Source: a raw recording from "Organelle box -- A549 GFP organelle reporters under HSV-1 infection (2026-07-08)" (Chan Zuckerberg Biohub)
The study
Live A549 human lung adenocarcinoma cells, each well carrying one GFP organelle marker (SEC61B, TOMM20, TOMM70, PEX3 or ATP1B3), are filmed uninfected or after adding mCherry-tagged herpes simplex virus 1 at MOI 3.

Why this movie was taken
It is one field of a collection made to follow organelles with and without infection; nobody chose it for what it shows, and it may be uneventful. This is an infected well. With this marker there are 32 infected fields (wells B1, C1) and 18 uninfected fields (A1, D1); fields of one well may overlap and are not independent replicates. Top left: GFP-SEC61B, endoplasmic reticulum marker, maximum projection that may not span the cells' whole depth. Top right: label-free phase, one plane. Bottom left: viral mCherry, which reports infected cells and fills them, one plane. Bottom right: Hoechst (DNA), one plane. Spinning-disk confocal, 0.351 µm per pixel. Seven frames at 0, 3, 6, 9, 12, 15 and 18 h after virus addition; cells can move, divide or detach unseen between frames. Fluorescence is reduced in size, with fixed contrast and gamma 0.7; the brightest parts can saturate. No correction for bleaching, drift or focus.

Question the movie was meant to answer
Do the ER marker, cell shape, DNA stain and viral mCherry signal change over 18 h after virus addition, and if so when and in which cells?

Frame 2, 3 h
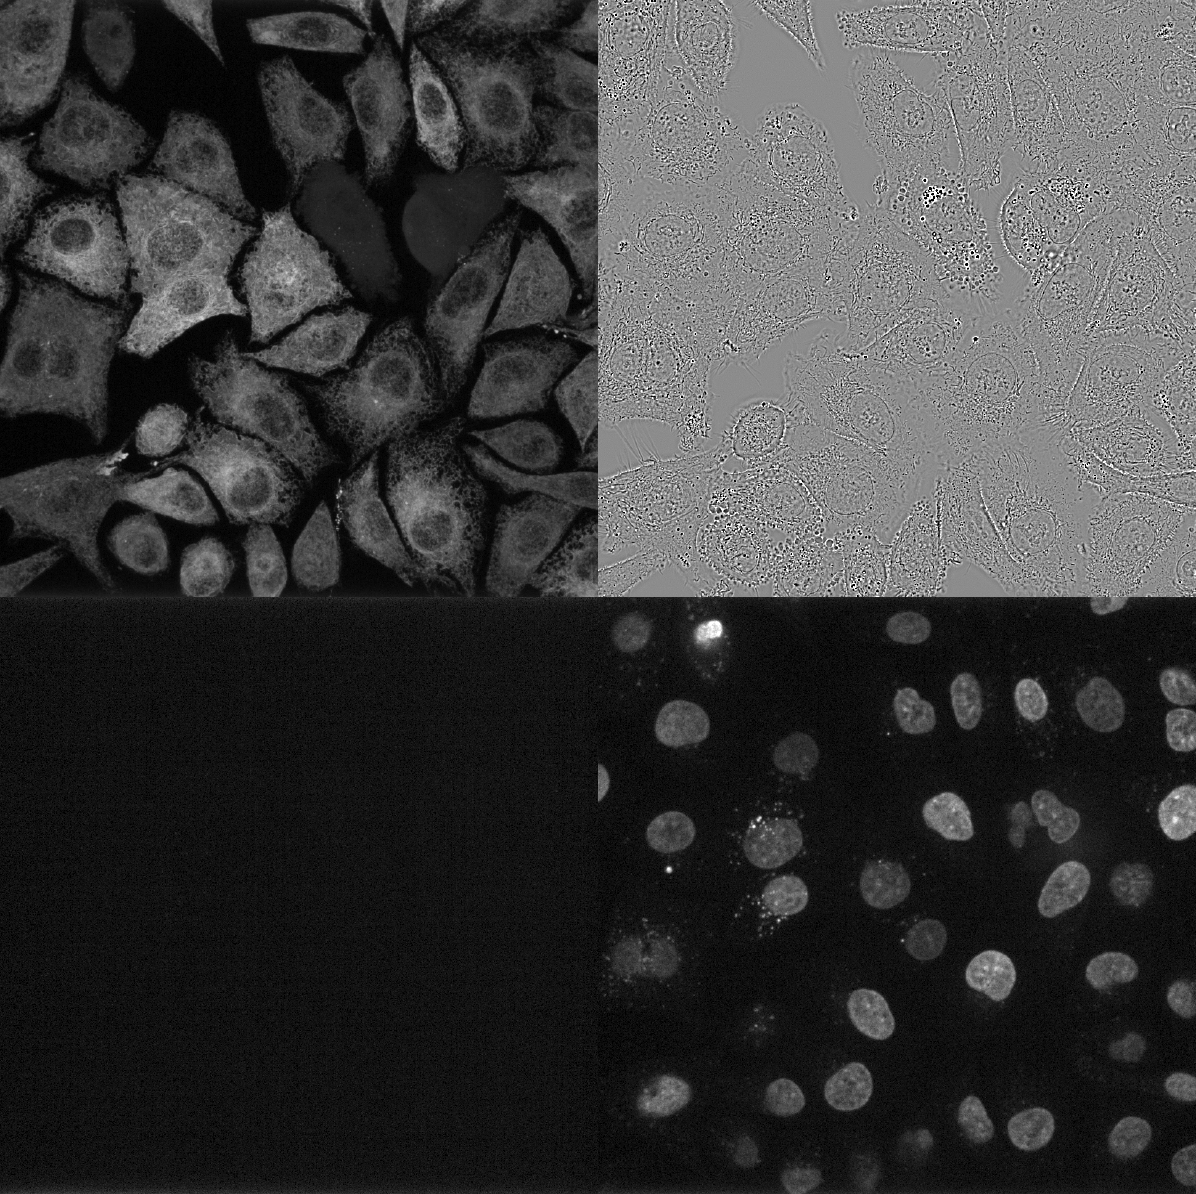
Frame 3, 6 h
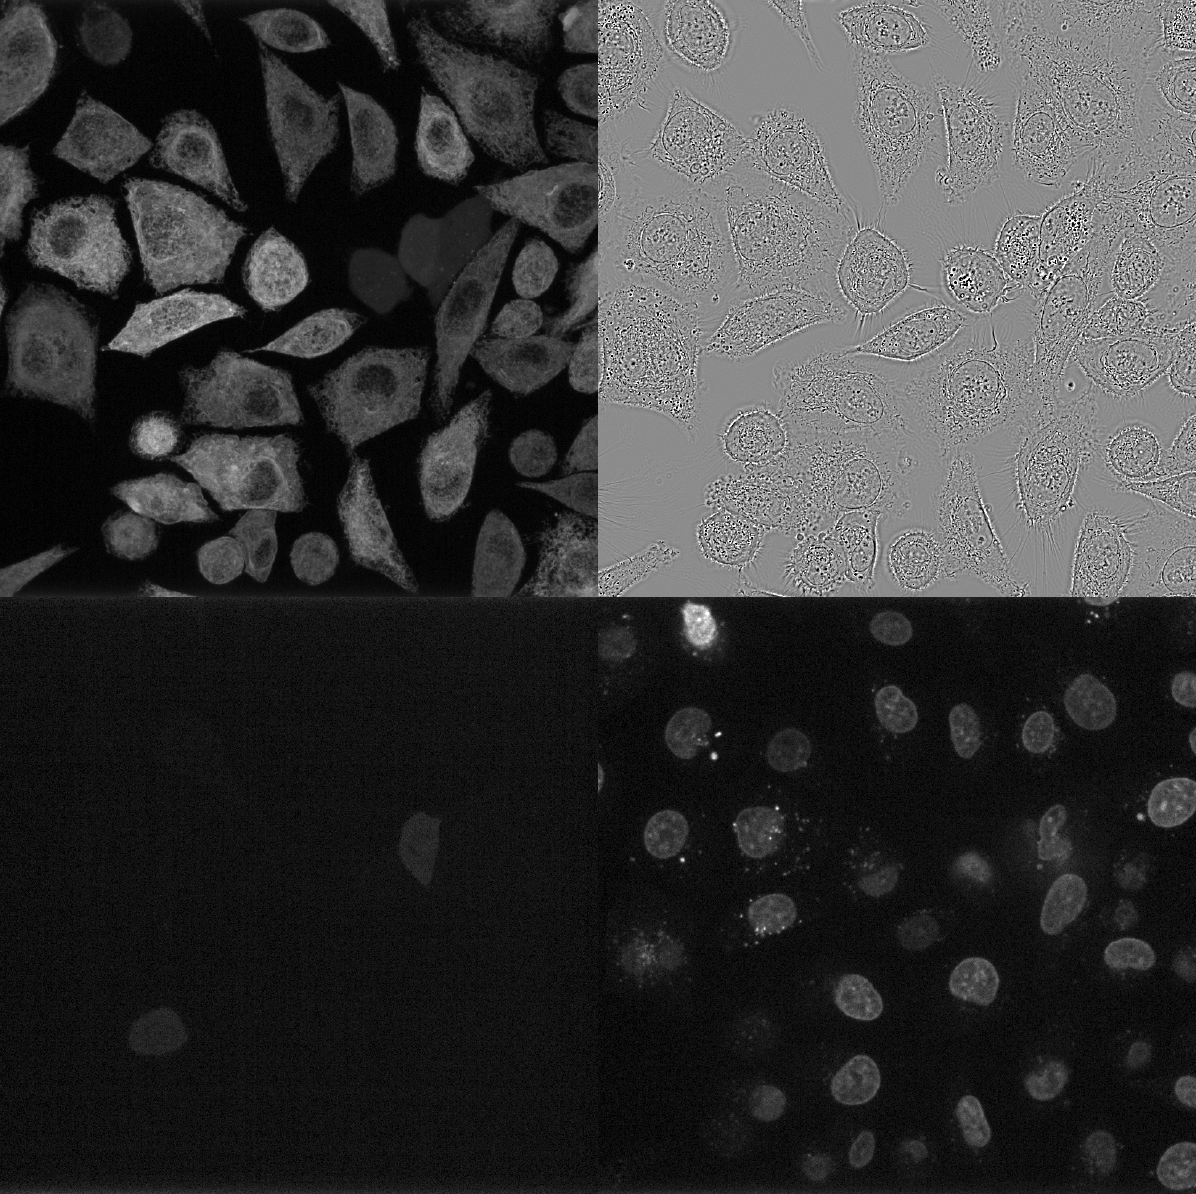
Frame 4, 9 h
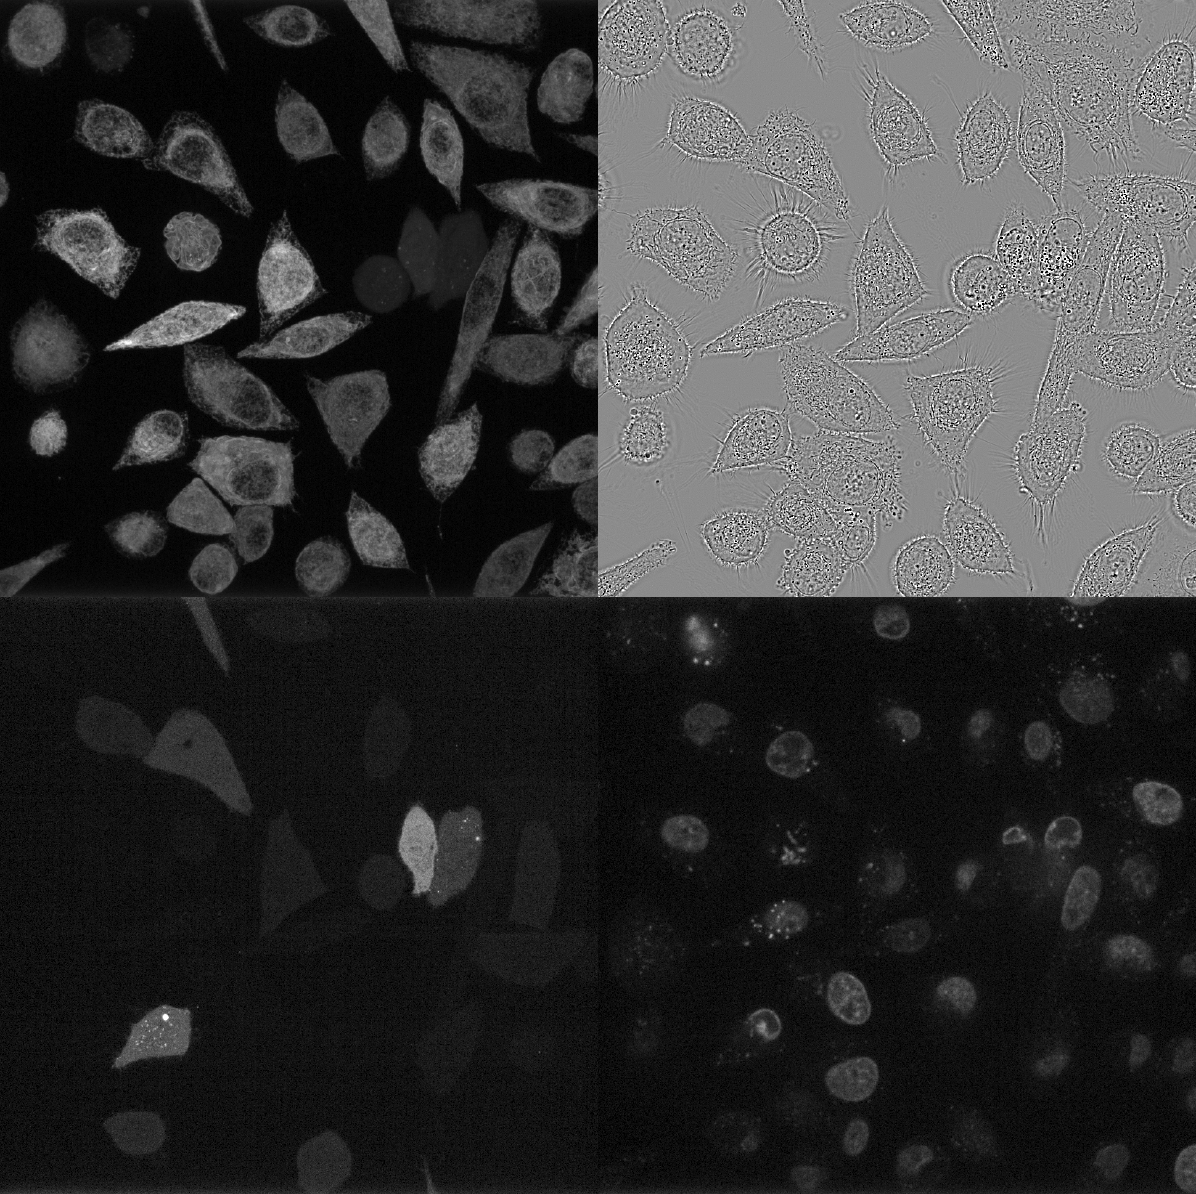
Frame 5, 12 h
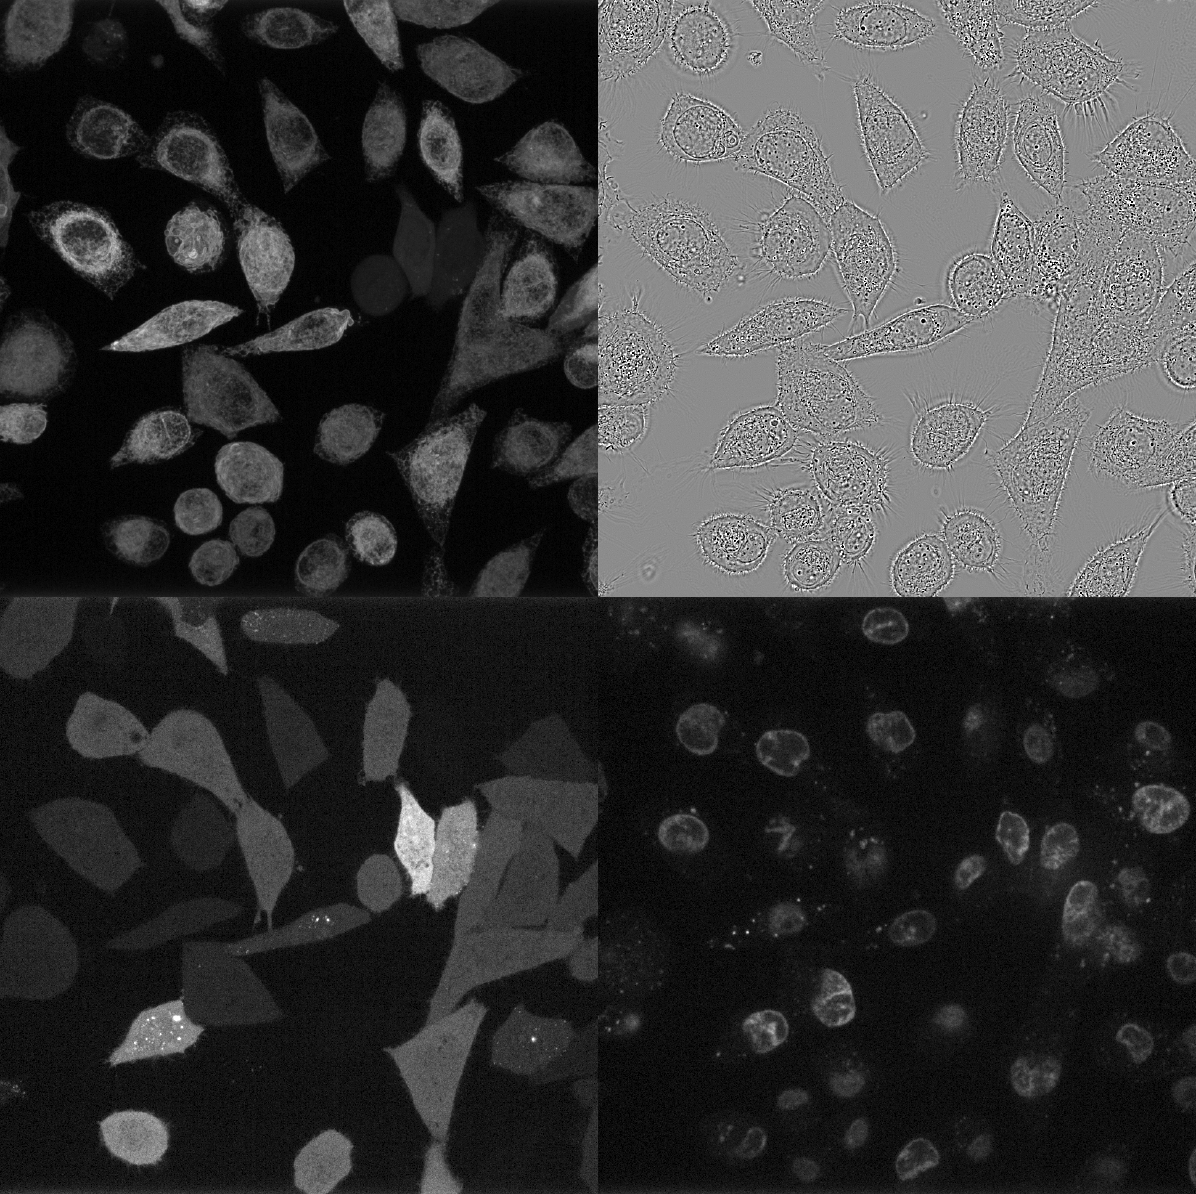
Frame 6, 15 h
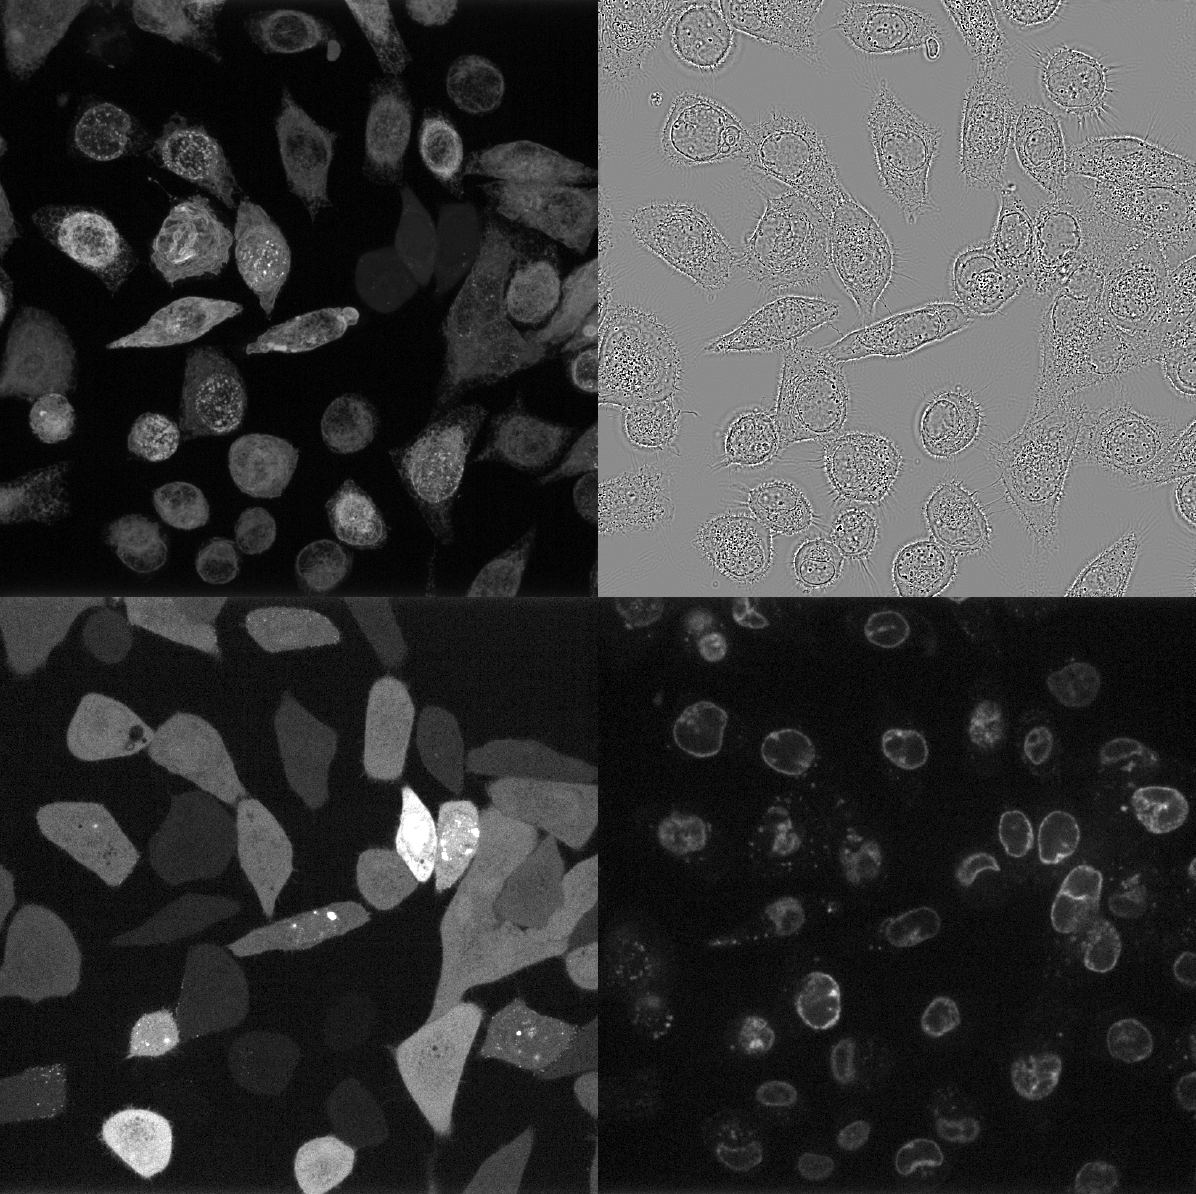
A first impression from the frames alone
Cells round up before detectable viral mCherry, and several spread again while the reporter rises. Seen: one cell is round by 3 h and many have retracted by 6 h, when only two clearly carry mCherry. The lower-left cell goes from sphere to teardrop by 9 h. By 18 h a cell right of centre is a polygon, a lower-cluster sphere is a spindle, and the upper cell rounded at 15 h is flat, all with new or faint mCherry. Covered area falls from 80% at 3 h to 43% at 18 h, whereas the uninfected fields examined do not contract. Known: rounding is a usual HSV-1 cytopathic effect, normally read as progressive. Inference: re-spreading while late markers advance suggests an early, transient contractile or de-adhesion phase separable from late damage, triggered by entry, immediate-early proteins or the inoculum itself.

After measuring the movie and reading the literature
Some rounded herpes-infected cells spread again
After herpes simplex virus is added, many lung-derived cells shrink before the virus's red reporter can be seen, and a minority of the rounded ones (7 cells in 8 automatic events, plus cells followed by eye) then flatten or grow corners while the red signal is appearing or rising.

What could not be tested comes first. The data hold no inactivated-virus wells and no stated mock inoculum, only 4 of 32 infected fields were measured, starting size was not matched, and one field, B1_4, shows no re-spreading. Cause and mechanism are therefore open.

What is seen is still clear. In the main field covered area falls from 82% at 3 h to 49% at 9 h, when 7% of the field is mCherry-positive. All four infected fields contract and neither uninfected field does. The four cells named by the first reader change shape as described, in GFP and phase, with small corrections.

The best single cells are in the other well. In C1_0 an isolated cell shrinks from 8449 to 3324 pixels by 6 h without detectable mCherry, is faintly red and still small at 9 h, doubles in area by 12 h as mCherry rises, then shrinks. A giant binucleate cell contracts at 6-9 h and re-spreads at 12-15 h; its two interphase nuclei make swap or mitosis very unlikely. In C1_2 a cell is spherical at 3 h, polygonal at 6 h with its first mCherry, and spherical at 18 h.

Re-spreading is a minority event: 8 of 25 round cell-intervals, from 7 cells, in 3 of 4 infected fields. All 8 were mCherry-positive afterwards, 5 newly so. The test missed 3 of the 4 named main cells and had only two control links, so this is not a true rate.

As a population, reporter-negative isolated cells shrink (0.77-fold per 3 h; 0 of 30 grow beyond 1.25-fold), while cells crossing into positivity do not (1.10). The contrast holds within time intervals and at four thresholds. Yet 22% of onset cells shrink by over a fifth, the main field's onset ratio is 1.03, B1_4's is 0.77, and uninfected links grow about as often. The population result says shrinking stops near onset; active spreading rests on individual cells. Bright cells shrink only slightly, so a universal third phase is not shown.

GFP is a maximum projection that may miss part of a tall cell, and the movie is reduced and gamma-adjusted; phase, a single plane, shows the same outlines, so projection did not create the shape changes. The single mCherry plane is a real concern: faint signal in tall round cells may be missed, sharpening the apparent link to onset.

The record reports none of this. The nearest opened paper places rounding at late gC reporter onset and its passages describe no reversal; pUL7-pUL51 delays rounding. Reversal of rounding in some HSV-1-infected cells is what I did not find in a limited open search; recalled older cytomegalovirus work remains unchecked.

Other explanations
1. Regression to the mean or ordinary shape fluctuation in already contracted cells. For: starting area unmatched; onset growth fraction like that of uninfected links. Against: 0 of 30 negative intervals expand, and individual cells double in area. About 35% as the reason for apparent coupling to onset.
2. Inoculum, medium change or imaging stress with recovery. For: contraction concentrated at 3-9 h in all four infected fields; mock handling of controls not stated. Against: some cells round only at 15 h. About 15% as trigger; particle contact or entry without gene expression is also open.
3. Single-plane reporter. A tall round cell may be poorly sampled by the one mCherry plane (Hoechst blurs in such cells), so faint mCherry may be missed until it flattens and coupling to onset be exaggerated. Against: round cells are seen positive at 6 h and 9 h and very bright late. About 20% as a contributor.
4. Mitosis. It occurs in uninfected D1_5. Against: no plate or daughter pair in the followed cells whose nuclei are in focus; the giant keeps two interphase nuclei. Some round nuclei are out of focus, so not excluded for every automatic event. About 5% as main cause.
5. Identity swaps in 3-h gaps. Against: binucleate giant and isolated cells. Can affect crowded cells, including the lower cluster. Under 5% for the whole effect.
6. Threshold or GFP brightness. Against: four thresholds, onset-class GFP mean falls 6-8%, phase agrees. Under 3%.
7. Pull or contact by neighbours: some re-spread cells touch others. About 5-10%.

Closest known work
Nearest opened: PMC7948757 (passages), eYFP-ICP0/gC-mCherry HSV-1 in HFF. Same: single-cell staging by reporter with shape change. Differs: cells start to round at stage 3, when late gC-mCherry appears, and are round at stage 4; the passages describe no re-spreading. Left as new: rounding before a (different) mCherry reporter is seen and reversal in some cells. Because the reporters differ, 'before mCherry' is not itself a contradiction.
PMC5215335 (passages): pUL7-pUL51 stabilises focal adhesions and delays rounding; fixed HFF-Tert cells, no re-spreading.
PMC10374626 (passages): HSV-1 cell states in HeLa and A549, a later subpopulation smaller and rounder; fixed, no reversal.
PMC5676043 (passages): live HSV-1 tracking that extracted size and roundness; passages report no reversal.
PMC5686157 (abstract only): mouse cytomegalovirus M25 needed for rounding.
PMC10165398 (abstract only): interphase rounding after partial adhesion loss with retraction fibres, no virus.
Recalled, not verified: early HSV rounding in older papers, and early rounding then relaxation in human cytomegalovirus. Either could make this a new case of a known kind.

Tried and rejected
Whole-field recovery as evidence: absent in main, B1_4 and C1_2 (about 40% from 9 h), partial in C1_0. First linking script failed on an empty frame, repaired in a check. Automatic re-spread test missed 3 of 4 named main cells and gave 2 control links, so it neither gives a true rate nor a control comparison. GFP brightening and threshold dependence rejected. A general late shrinking phase: not supported (bright class 0.93; 17% shrank >20%). A general expansion at onset: not supported (22% shrank >20%; main 1.03, B1_4 0.77); 'shrinking stops' is safer. Early outlines of the C1_0 giant and two upper C1_0 cells merge with neighbours and were not used. Ten searches gave no report of HSV re-spreading.

